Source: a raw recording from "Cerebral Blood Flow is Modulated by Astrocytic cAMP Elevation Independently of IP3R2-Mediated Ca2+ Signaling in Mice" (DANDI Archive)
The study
The authors ask whether a rise in cAMP in mouse cortical astrocytes changes blood vessel diameter, and whether this needs calcium release through the IP3 receptor type 2. Astrocytes express bPAC, an AAV-delivered bacterial enzyme that makes cAMP under blue light.

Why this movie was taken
It is one of several two-channel recordings, from different mice and fields, following astrocyte cAMP and calcium together around blue light. It is not selected for its content and may be uneventful. Female C57BL/6j mouse, 11 weeks, somatosensory cortex, two-photon imaging of one field; whether she was awake or anaesthetised is not stated. Left: Pink Flamindo, brighter when cAMP rises. Right: GCaMP, brighter when calcium rises. The clock (0 to 149 s) counts stored frames, one per 'second'; the true interval and the scale are unknown. Both channels go dark at 36 to 38, probably detector shielding during the blue-light pulse, whose time is not stored. Only frames 1-150 of 299 are shown, resized and smoothed, with fixed contrast set separately per panel. Motion and bleaching are uncorrected; grain and fine ripples are detector noise.

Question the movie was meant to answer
Does the cAMP or calcium signal in astrocytes differ before and after the blue light, and if so where and when?

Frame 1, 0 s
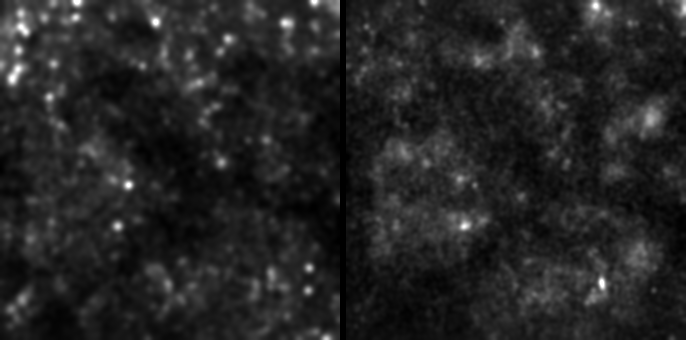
Astrocytes fill this patch of mouse somatosensory cortex with fine, sponge-like processes that contact synapses and wrap vessels as endfeet. They normally make cAMP when transmitters such as noradrenaline or adenosine act on Gs-coupled receptors, and cAMP then acts through PKA and Epac. Their larger calcium events come mostly from ER release through IP3R2 after Gq signalling, while small local events in processes can also use calcium entry. bPAC bypasses the receptors: blue light should make cAMP directly, so the recording can ask whether cAMP rises and whether calcium follows.

The tissue is now at its starting state, before the dark frames that probably mark the pulse. Pink Flamindo is weak across most of the neuropil, consistent with low cAMP, although brightness also depends on sensor expression. Its sharp puncta, densest in one corner, are probably sensor aggregates or autofluorescent lysosomes rather than cAMP hotspots. GCaMP outlines hazy patches, probably parts of astrocyte territories, with a few brighter spots that could be calcium microdomains or simply dense expression; only change over time can separate these. Darker zones between patches may be vessels, neuronal somata or poorly labelled tissue, and no vessel wall or endfoot can be identified confidently.

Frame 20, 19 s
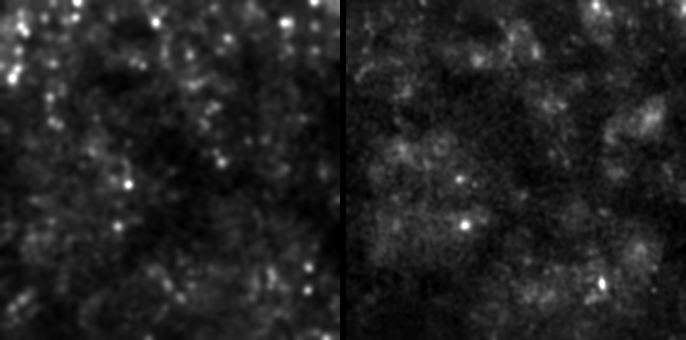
The astrocytes hold a steady baseline over this interval, with no sustained cAMP rise and no calcium wave. Pink Flamindo stays weak across the neuropil, as expected if basal adenylyl cyclase activity and phosphodiesterase breakdown are roughly balanced. It also does not climb progressively, so the imaging laser is probably not driving bPAC strongly, although cAMP already raised before recording began would look the same.

The Pink Flamindo puncta keep their positions, and neighbouring ones brighten and dim back and forth without a trend. This favours aggregates or lysosomes shifting slightly through focus over local cAMP pulses.

In GCaMP, the same patches and the two brightest spots persist throughout. That makes brief calcium microdomains less likely there and dense expression more likely, though lasting high calcium remains possible. A smaller spot nearby looks sharper at 19 s, but this is within the earlier flicker. Slow or small calcium events could still be hidden by noise.

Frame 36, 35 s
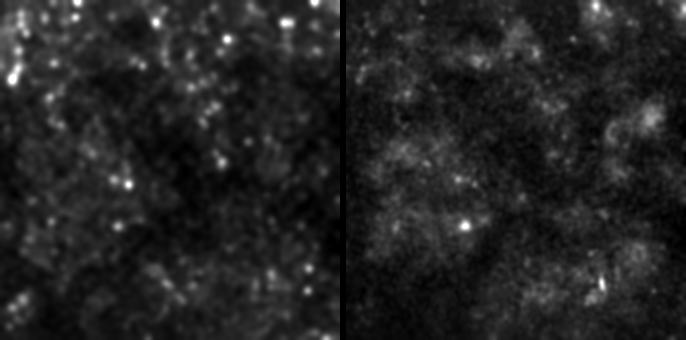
The astrocytes are still at rest in the last moments before the dark frames, so this is the reference state against which any bPAC effect must be judged. Pink Flamindo shows no spreading rise in the neuropil, which means cAMP synthesis and breakdown still look balanced, or any change is too small for this sensor to show. One punctum beside a brighter, steadier one strengthens by 22 s, weakens around 30 to 32 s and returns at 35 s. Such reversals fit small focus shifts or noise better than a local cAMP signal.

GCaMP keeps the same patches, with no wave passing between them and no patch switching on, so no large IP3R2-type calcium release is visible. The small spot noted at 19 s fades and partly returns without a trend, which weakens the case for a calcium event there. The elongated spot is thinner at 35 s, but one frame cannot separate a calcium fall from slight movement.

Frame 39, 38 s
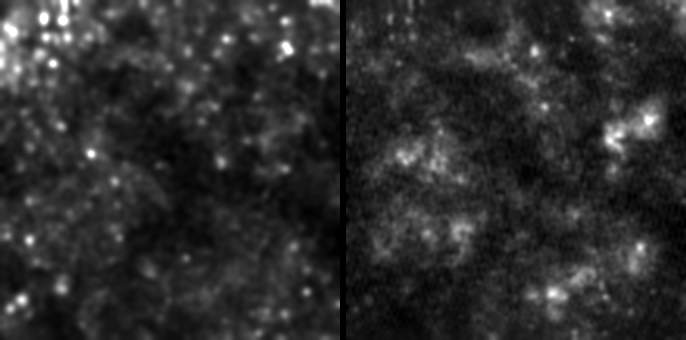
The astrocytes come out of the dark interval lying differently in the imaging plane, so this first look after the probable blue pulse cannot yet be compared directly with rest. Pink Flamindo puncta that held their places until 35 s have vanished or been replaced by others nearby, and GCaMP loses its two sharpest spots at the same time. Aggregates do not rearrange that fast, so the tissue probably shifted, perhaps because the mouse moved. Puncta stretched along one edge in both channels suggest it was still moving.

GCaMP is brighter in several separate parts of astrocyte territories, most clearly in the right-edge patch, which nearly doubles. Calcium release could do this, but so could a plane through more strongly expressing processes. Pink Flamindo also brightens, by about a fifth on the displayed scale and over most of the field, most in the puncta-rich corner and least in the opposite one. bPAC-made cAMP could raise the sensor this widely, but the new puncta point first to newly exposed tissue; a real rise should persist or grow once the tissue settles.

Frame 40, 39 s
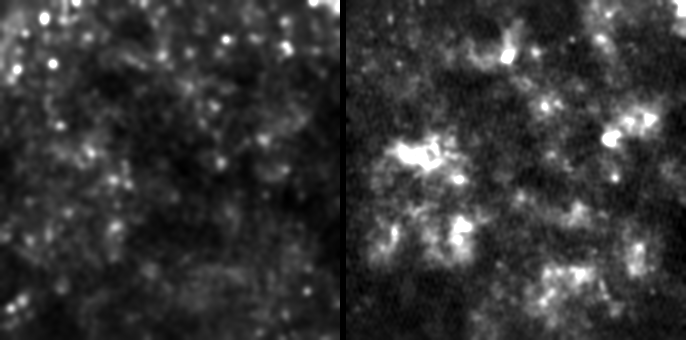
Astrocyte calcium is now rising in several separate territories almost together. GCaMP jumps in patches that were already brightening at 38 s, most strongly in a clump that reaches about three and a half times its resting signal around a small dark gap, perhaps a process wrapping something unlabelled. Other patches, including one near the upper edge, light up in the same interval with no front passing between them. Several Pink Flamindo puncta hold their places and the edge stretching has gone, so movement alone explains this poorly; the 38 s brightening was probably the start of a calcium rise.

Pink Flamindo stays about a fifth brighter than at rest. Its puncta-rich corner dims as the tissue settles, while territories whose GCaMP jumps brighten with it. That match could be cAMP made beside calcium, but GCaMP light leaking into this channel would look the same. bPAC-made cAMP could promote IP3R2 release through PKA or Epac. Noradrenaline released by arousal or movement could also recruit many astrocytes through Gq-coupled receptors, and in other work brief noradrenaline release raised cortical astrocyte calcium with little or no cAMP rise (PMC6981284). The frames cannot separate these.

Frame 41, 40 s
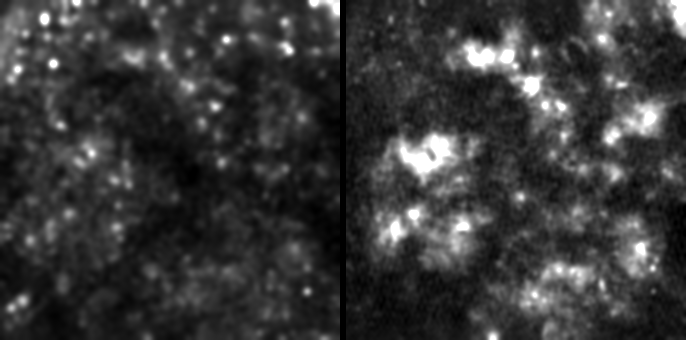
The astrocytes' calcium activity is now shifting between parts of their territories rather than rising everywhere, and the summed signal is at its highest. GCaMP jumps in the upper patch, where one bright spot becomes a saturated cluster, and in a string of spots running from it toward the middle of the field. The clump around the dark gap stays saturated and broadens, while bright spots in the patch near the right edge and the paired lower patch weaken. Release from ER stores starting and ending separately in different processes would produce this; one step cannot show whether the string is a spreading wave.

Pink Flamindo is still about a fifth brighter than at rest over most of the field, and it gains most where the upper GCaMP spots appear, while a punctum near the weakened right-edge spot fades. Local cAMP could follow calcium, but such close pairing fits GCaMP bleed-through at least as well. Many other puncta stay fixed, arguing against another large whole-field shift.

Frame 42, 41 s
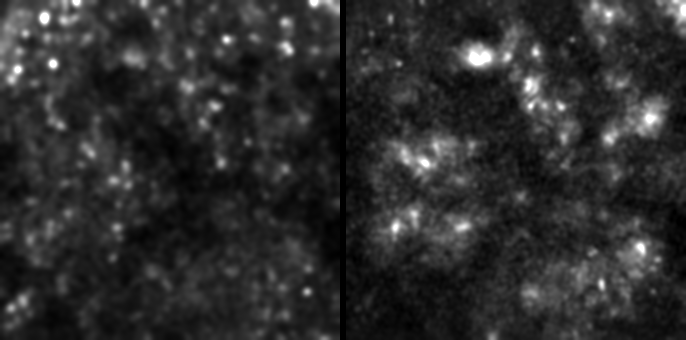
Astrocyte calcium is now falling in most of the territories that had lit up, so the event looks brief and made of local rises rather than a lasting high-calcium state. In GCaMP, the saturated clump drops to a few spots around its dark gap, the upper cluster shrinks mainly to one saturated spot, and the arc near the lower edge fades to haze. The string from the upper patch dims without advancing, which weakens the case for a spreading wave. ER release has probably slowed while SERCA and plasma-membrane pumps clear calcium; the puncta pattern barely changes, so focus contributes little.

Pink Flamindo falls with GCaMP, from about a fifth to about an eighth above rest, including its pair of spots at the clump and one in the upper cluster. A shared rise and fall in the same places fits bleed-through better than cAMP, which would need to be broken down just as fast. The part that remains could be the displaced plane or a modest cAMP rise.

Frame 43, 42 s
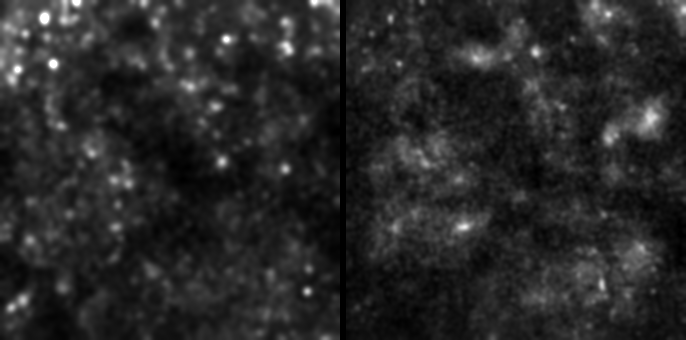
The astrocytes are ending most of their calcium event together: territories that rose at slightly different times are now returning toward a hazy, resting look. In GCaMP, the saturated upper cluster collapses to faint haze, the string below it nearly disappears, and the clump around the dark gap and the lower-right patch lose their hotspots. Two small GCaMP spots near the upper cluster stay sharp, so defocus alone explains this poorly. IP3 breakdown and calcium inhibition of IP3 receptors probably stop release, while pumps empty these thin processes quickly. The fall is uneven: the right-edge patch and one half of the paired lower patch stay bright, through continuing release, dense expression or the displaced plane.

Pink Flamindo has now lost much of its 39 to 40 s gain, while its puncta kept nearly the same pattern. At each place that fall is about one-seventh of the GCaMP fall. Recordings from other mice with much dimmer Pink Flamindo show nearly the same ratio, as leaked GCaMP light would and a cAMP sensor should not. What remains is about 8% above rest. A small cAMP rise could cause that, but the plane has not yet returned to its resting position.

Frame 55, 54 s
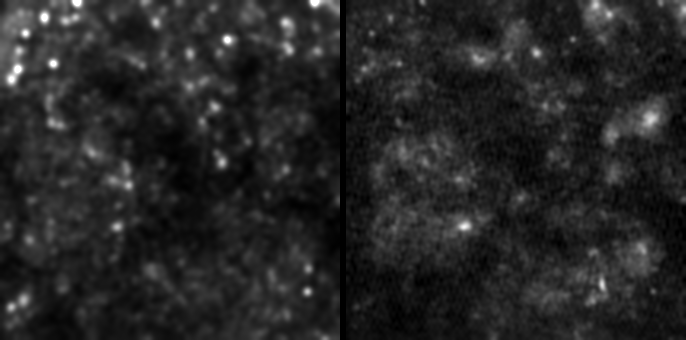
The astrocytes are now quiet again, with calcium back at a low, patchy level and no second event or spreading wave. In GCaMP, the territories that collapsed by 42 s stay hazy through 54 s, so release has probably stopped and pumps are holding cytosolic calcium down. The right-edge patch stays above its starting brightness but fades slowly, and the bright spot in the paired lower patch persists. That favours dense expression in a slowly returning plane, though lasting local calcium remains possible.

Pink Flamindo does not return fully to rest: it stays about 7 to 9% brighter through these frames, although calcium has subsided. In other work, noradrenaline-driven Pink Flamindo responses in cortical astrocytes were about 4 to 18% and outlasted calcium (PMC6981284), so this is large enough to be cAMP. It is not proof, because the puncta show the tissue still displaced from its resting plane and easing back, and a brighter plane would persist in the same way. The calcium event therefore has, at most, a small and uncertain cAMP partner.

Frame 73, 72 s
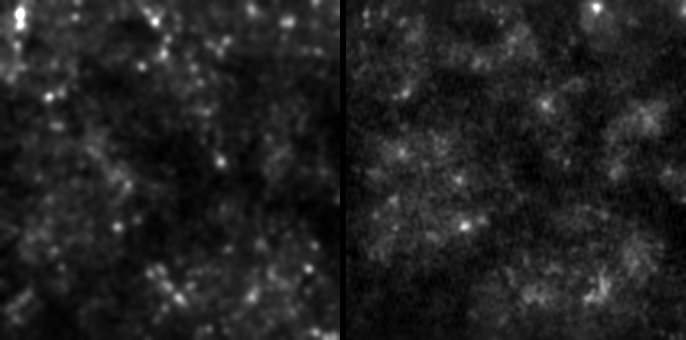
The astrocytes stay near rest through 69 s, with no territory-wide calcium event in GCaMP. One process at the edge of the right-edge patch shows a sharp GCaMP spot at 57 s, more than doubling for one frame and gone at 58 s. It could be a local calcium microdomain, through brief store release or calcium entry, but a single sighting cannot establish that. Pink Flamindo brightens faintly at the same point and moment, by about a tenth of the GCaMP gain, which again fits bleed-through.

Pink Flamindo stays roughly 7% above its starting level to 68 s, then falls over 69 to 72 s as the puncta pattern changes. That timing ties much of its excess to the tissue plane, though a cAMP rise ending then is not excluded.

At 72 s the tissue has probably shifted again, most likely in depth or unevenly, because many Pink Flamindo puncta are replaced while a few stay fixed. The new GCaMP spots and the dimmer right-edge patch therefore cannot yet be read as calcium changes. A similar shift preceded the 39 s event. If movement or arousal drove that calcium rise, another could follow now.

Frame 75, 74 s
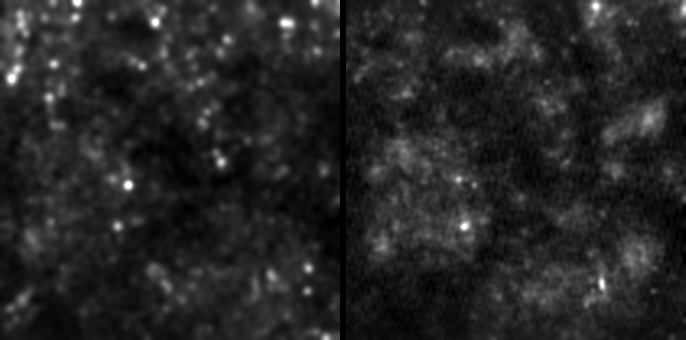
The astrocytes may be starting a weak second calcium response to this shift. GCaMP keeps the same hazy territories, but by 74 s several are slightly above their resting level: a process just below the bright spot of the paired lower patch by about half, and haze in the lower-left, lower-right and clump territories by some 10 to 20%. No wave passes between them. This is far weaker than at 39 s, when nearly the whole field rose, so movement or arousal of this size is at best a weak trigger; ER stores or receptors could also still be recovering.

Pink Flamindo shows the plane still changing, mostly between 73 and 74 s. A hazy streak, perhaps an astrocyte process, fades while the punctum at its end sharpens to saturation, and other puncta appear or dim around fixed neighbours. Uneven movement in depth explains these opposite changes better than cAMP. One GCaMP spot in a lower territory also becomes compact and brighter, but focus could do that too. Pink Flamindo haze only recovers from its dip at 72 to 73 s to about the resting level, so no broad cAMP rise is evident.

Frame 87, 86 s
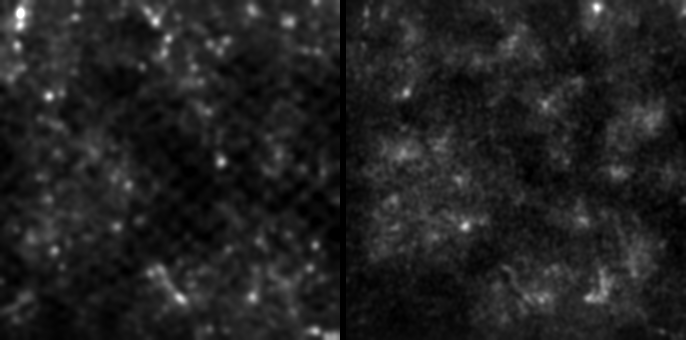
Astrocytes in several territories make a second, weak calcium rise after the shift. In GCaMP, a process beside the persistent spot of the lower paired patch brightens about 2.4-fold at 75 to 76 s and fades by 78 to 79 s. The clump above it climbs by nearly 40% by 78 s, and the lower-edge, lower-right and upper territories gain some 15 to 30%. At 77 s about a third of the field is above its resting range; by 80 to 82 s nearly all of it has returned. Most Pink Flamindo puncta hold still and its brightness stays near rest, so this is probably real calcium: brief release or entry, then pumping out. Arousal with the movement could recruit these cells, but the response is much smaller than at 39 s.

A corner of the clump flashes for one frame at 81 s. The compact spot in another lower territory strengthens by 77 s and stays bright to 84 s, through lasting local calcium or slight focus drift. At 86 s the plane has shifted again: that spot becomes a branched shape and a Pink Flamindo streak sharpens as many puncta vanish, so these changes cannot be read as signalling. No broad cAMP rise appears.

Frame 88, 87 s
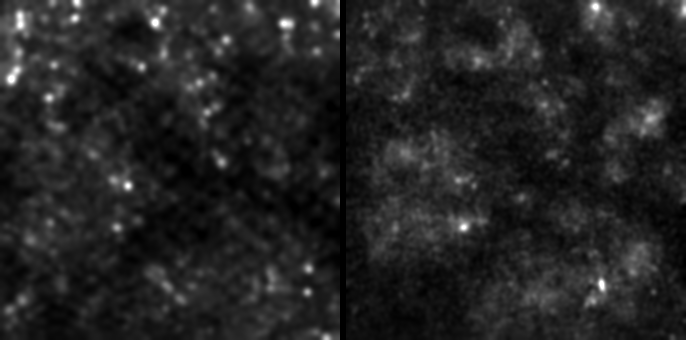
The astrocytes are probably sliding partly back toward their earlier plane, so most of this one-frame change is tissue movement rather than signalling. In GCaMP, the branched shape in the lower territory shrinks to a compact spot again, while the Pink Flamindo streak, perhaps a process, fades and several puncta sharpen or reappear around a few that stay fixed. Such mixed changes within one clock second fit an uneven depth shift. They support the 86 s reading that the branch was a process cut differently, not calcium spreading along it.

GCaMP also brightens in the upper patch, the right-edge patch and the bright spot of the paired lower patch. All three had dimmed at 86 s and now only regain about their usual level, so a returning plane explains them without new calcium release.

Pink Flamindo haze brightens with them, most on the puncta-rich side, but likewise only recovers toward its level before the shift. It therefore gives no evidence of bPAC-made cAMP.

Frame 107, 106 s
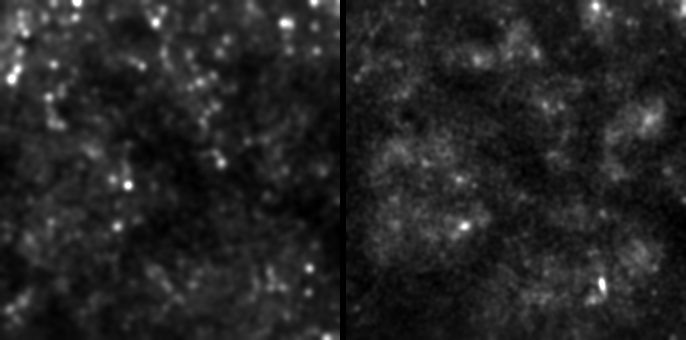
The astrocytes are at rest again, with low, patchy calcium and no visible cAMP rise through 106 s. Most Pink Flamindo puncta hold their places, so the plane has largely settled and a broad change should be easier to see. In GCaMP, the right-edge patch, the bright spot in the paired lower patch and the compact spot near the lower edge persist. The clump gains only about 10 to 15% at 88 to 89 s before returning, and other territories only flicker, so the recovery at 87 s did not build into an event.

The 86 to 87 s shift therefore brought at most a faint, local calcium response, whereas the 72 s shift was followed by a weak rise in several territories. Movement, or the arousal that comes with it, recruits these astrocytes unevenly, and neither shift approached the size of the 39 s event. A light-linked contribution then remains possible, but arousal may also have differed. The Pink Flamindo neuropil varies slightly without a trend and lies near its starting level, giving no support for a slowly accumulating cAMP response, although a small one could remain undetected.

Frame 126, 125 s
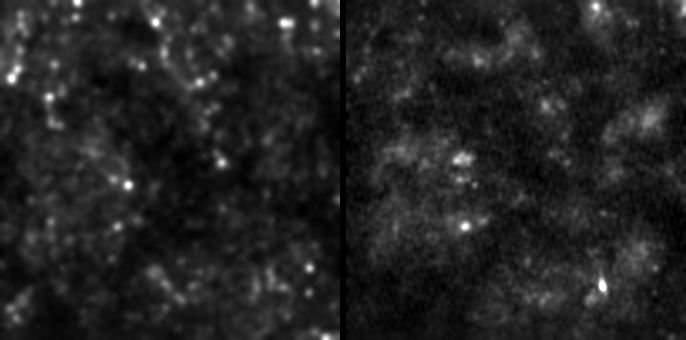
One small part of an astrocyte territory probably raises its calcium while the rest of the tissue stays quiet. In GCaMP, a cluster absent at 116 s appears by 118 to 119 s in the upper part of the paired patch, persists at 122 s, and is compact and brightest at 125 s. The small spots just below it, the lower bright spot and the surrounding haze show no matching rise. Most Pink Flamindo puncta hold still through 122 s, so movement explains the onset poorly. Store release through IP3R2 or local calcium entry could confine calcium to a few processes like this, building over several clock seconds rather than in one jump as at 39 s.

Pink Flamindo brightens slightly within the same cluster, by about one-seventh of the GCaMP gain. That is the proportion seen at 39 to 42 s, so bleed-through is more likely than local cAMP. At 125 s, faint Pink Flamindo streaks sharpen, one beside this cluster, so a slight focus change may add to the last brightening. The wider neuropil shows no cAMP rise. So long after the dark frames, and with no visible shift before it, this event looks more spontaneous than light-driven.

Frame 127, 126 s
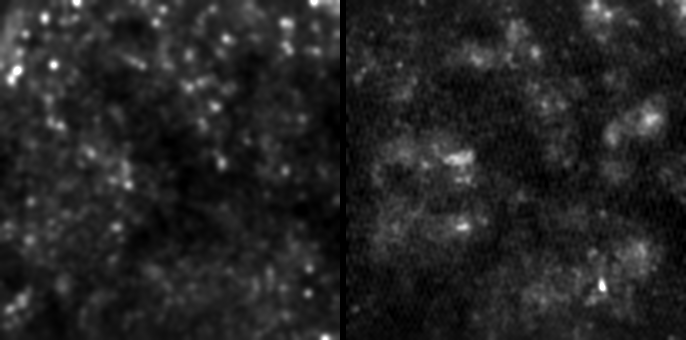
The astrocytes have moved in depth again, so this one-frame step mostly shows different processes in the plane. Some Pink Flamindo puncta sharpen, others dim, and a short streak appears beside a spot that fades, all around neighbours that stay fixed. The faint streaks at 125 s were probably the start of this shift, so the cluster's last brightening then counts for less as calcium.

The GCaMP cluster in the upper part of the paired patch stays bright and widens sideways. Its calcium could be spreading into adjoining processes, but a new cut through the same structure would look alike. The right-edge patch also brightens and shows a second lobe, and a spot in the upper patch sharpens. Several territories brightening alongside a shift recalls 38 s, so an arousal-driven calcium rise could be starting; a further climb in a steady plane would support it.

Pink Flamindo haze strengthens only near the puncta-rich corner and its edge, which the shift can explain, so a cAMP rise is still not evident.

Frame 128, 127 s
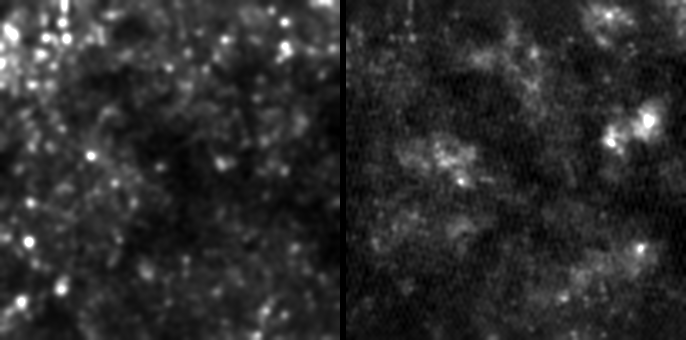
The astrocytes are still being carried through the imaging plane, now by a larger shift than at 126 s, so most of this change is again different tissue rather than signalling. Pink Flamindo puncta are replaced across much of the field, and spots stretched along the upper edge in both channels recall the movement at 38 s. In GCaMP, the long-lasting spots in the lower half of the paired patch and near the lower edge vanish together, as expected if densely expressing processes left the plane.

The right-edge patch does the opposite: both lobes climb to near saturation, about the level they showed at 38 s. Reaching the same brightness in a similar plane favours a new cut through this cell over calcium release, though early release is not excluded. The cluster in the upper paired patch breaks into dimmer spots, weakening my 126 s idea of calcium spreading there.

Pink Flamindo brightens by about a third over most of the field, most at the puncta-rich corner and least in the opposite one. The 38 s brightening had the same uneven pattern, so changing the plane alone can produce it; newly exposed tissue fits better than cAMP.

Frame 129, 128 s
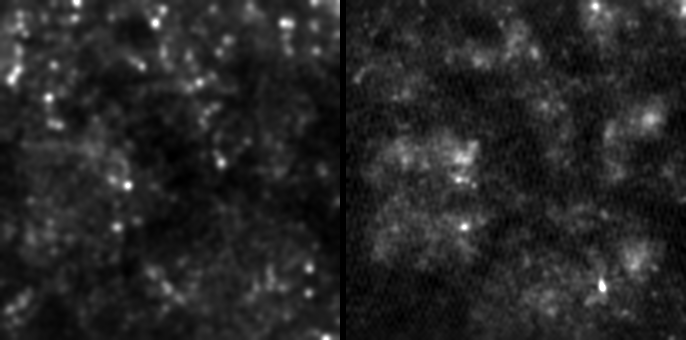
The astrocytes swing back toward their earlier plane, so much of this step again reflects tissue movement, but a weak calcium rise may be starting. GCaMP regains a sharp spot in the lower half of the paired patch and another near the lower edge, about where the long-lasting spots vanished at 127 s. Their return supports densely expressing processes leaving and re-entering the plane, rather than calcium switching off and on. Pink Flamindo puncta return to nearly the pattern they had before the shift.

The right-edge patch drops from near saturation to a hazy lobe with one modest spot, as a passing cut through brighter tissue would, which weakens the early release I considered at 126 and 127 s. Other territories do not fall back with it: the clump is about 40% above rest, the process below the lower paired spot about half above, and the lower-right patch also raised. With the plane nearly restored, calcium explains these better than movement does. The upper paired patch keeps its bright cluster.

The rise is far weaker than at 39 s. The Pink Flamindo corner loses its extra haze and puncta and overall brightness returns to near rest, supporting newly exposed tissue at 127 s rather than cAMP.

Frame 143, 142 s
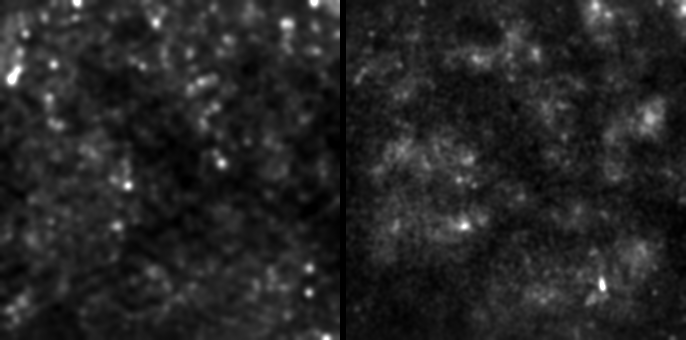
The astrocytes complete a third, weak multi-territory calcium rise, then only small regions stay active. At 129 s GCaMP is above its resting range over about a third of the field: the clump is about 60% up, and the process below the lower paired spot brightens about 2.5-fold, where it also fired at 75 to 76 s. Most of this is gone by 131 s. The cluster in the upper paired patch stays bright, becomes compact by 135 s and peaks at 137 s, then drops by 140 s and fades to small spots by 142 s. A spot beside the right-edge patch is sharp only at 137 s, at the process that flashed at 57 s. Most Pink Flamindo puncta hold still, so brief release or entry followed by pumping fits better than movement, and the same processes seem to be reused.

Pink Flamindo follows the cluster and brightens faintly at the 137 s spot, by about an eighth of the GCaMP gain each time, again as bleed-through would. The neuropil shows no abrupt cAMP rise. As after 72 s, a weak multi-territory response came with the shift, so movement or arousal can recruit several territories, but with far less calcium than at 39 s.

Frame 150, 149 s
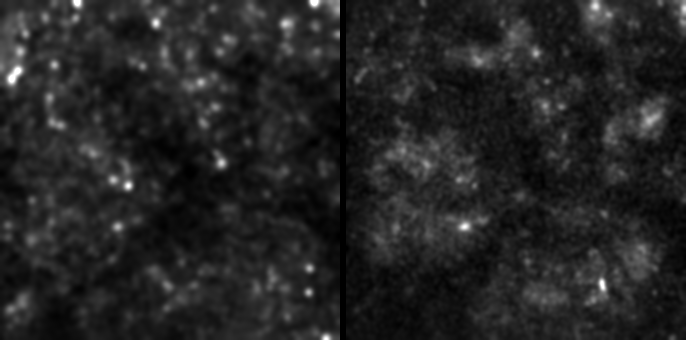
The astrocytes stay at rest through 149 s, with low, patchy calcium and no abrupt cAMP rise. In GCaMP, the upper paired cluster leaves only haze and faint spots, and the spot beside the right-edge patch does not return, so both local rises have ended and pumps are probably keeping cytosolic calcium low. The lower paired and lower-edge spots persist, again favouring dense expression. Pink Flamindo puncta mostly hold their positions, and the haze is steady but about 4% above its starting level, a drift with no light to explain it that limits how small a cAMP change can be trusted.

Over these frames, then, the main before-after difference is the multi-territory calcium event at 39 to 42 s, just after the dark interval. Weak versions near 74 to 79 s and 128 to 130 s followed tissue shifts without any dark interval, so movement or arousal can contribute; the first was several-fold larger. Pink Flamindo rose with that calcium, mostly as bleed-through would, then stayed about 8% up until about 70 s in a displaced plane. Without a light-free control or IP3R2 loss, this recording cannot show that cAMP caused the calcium event, and a modest cAMP rise remains possible.

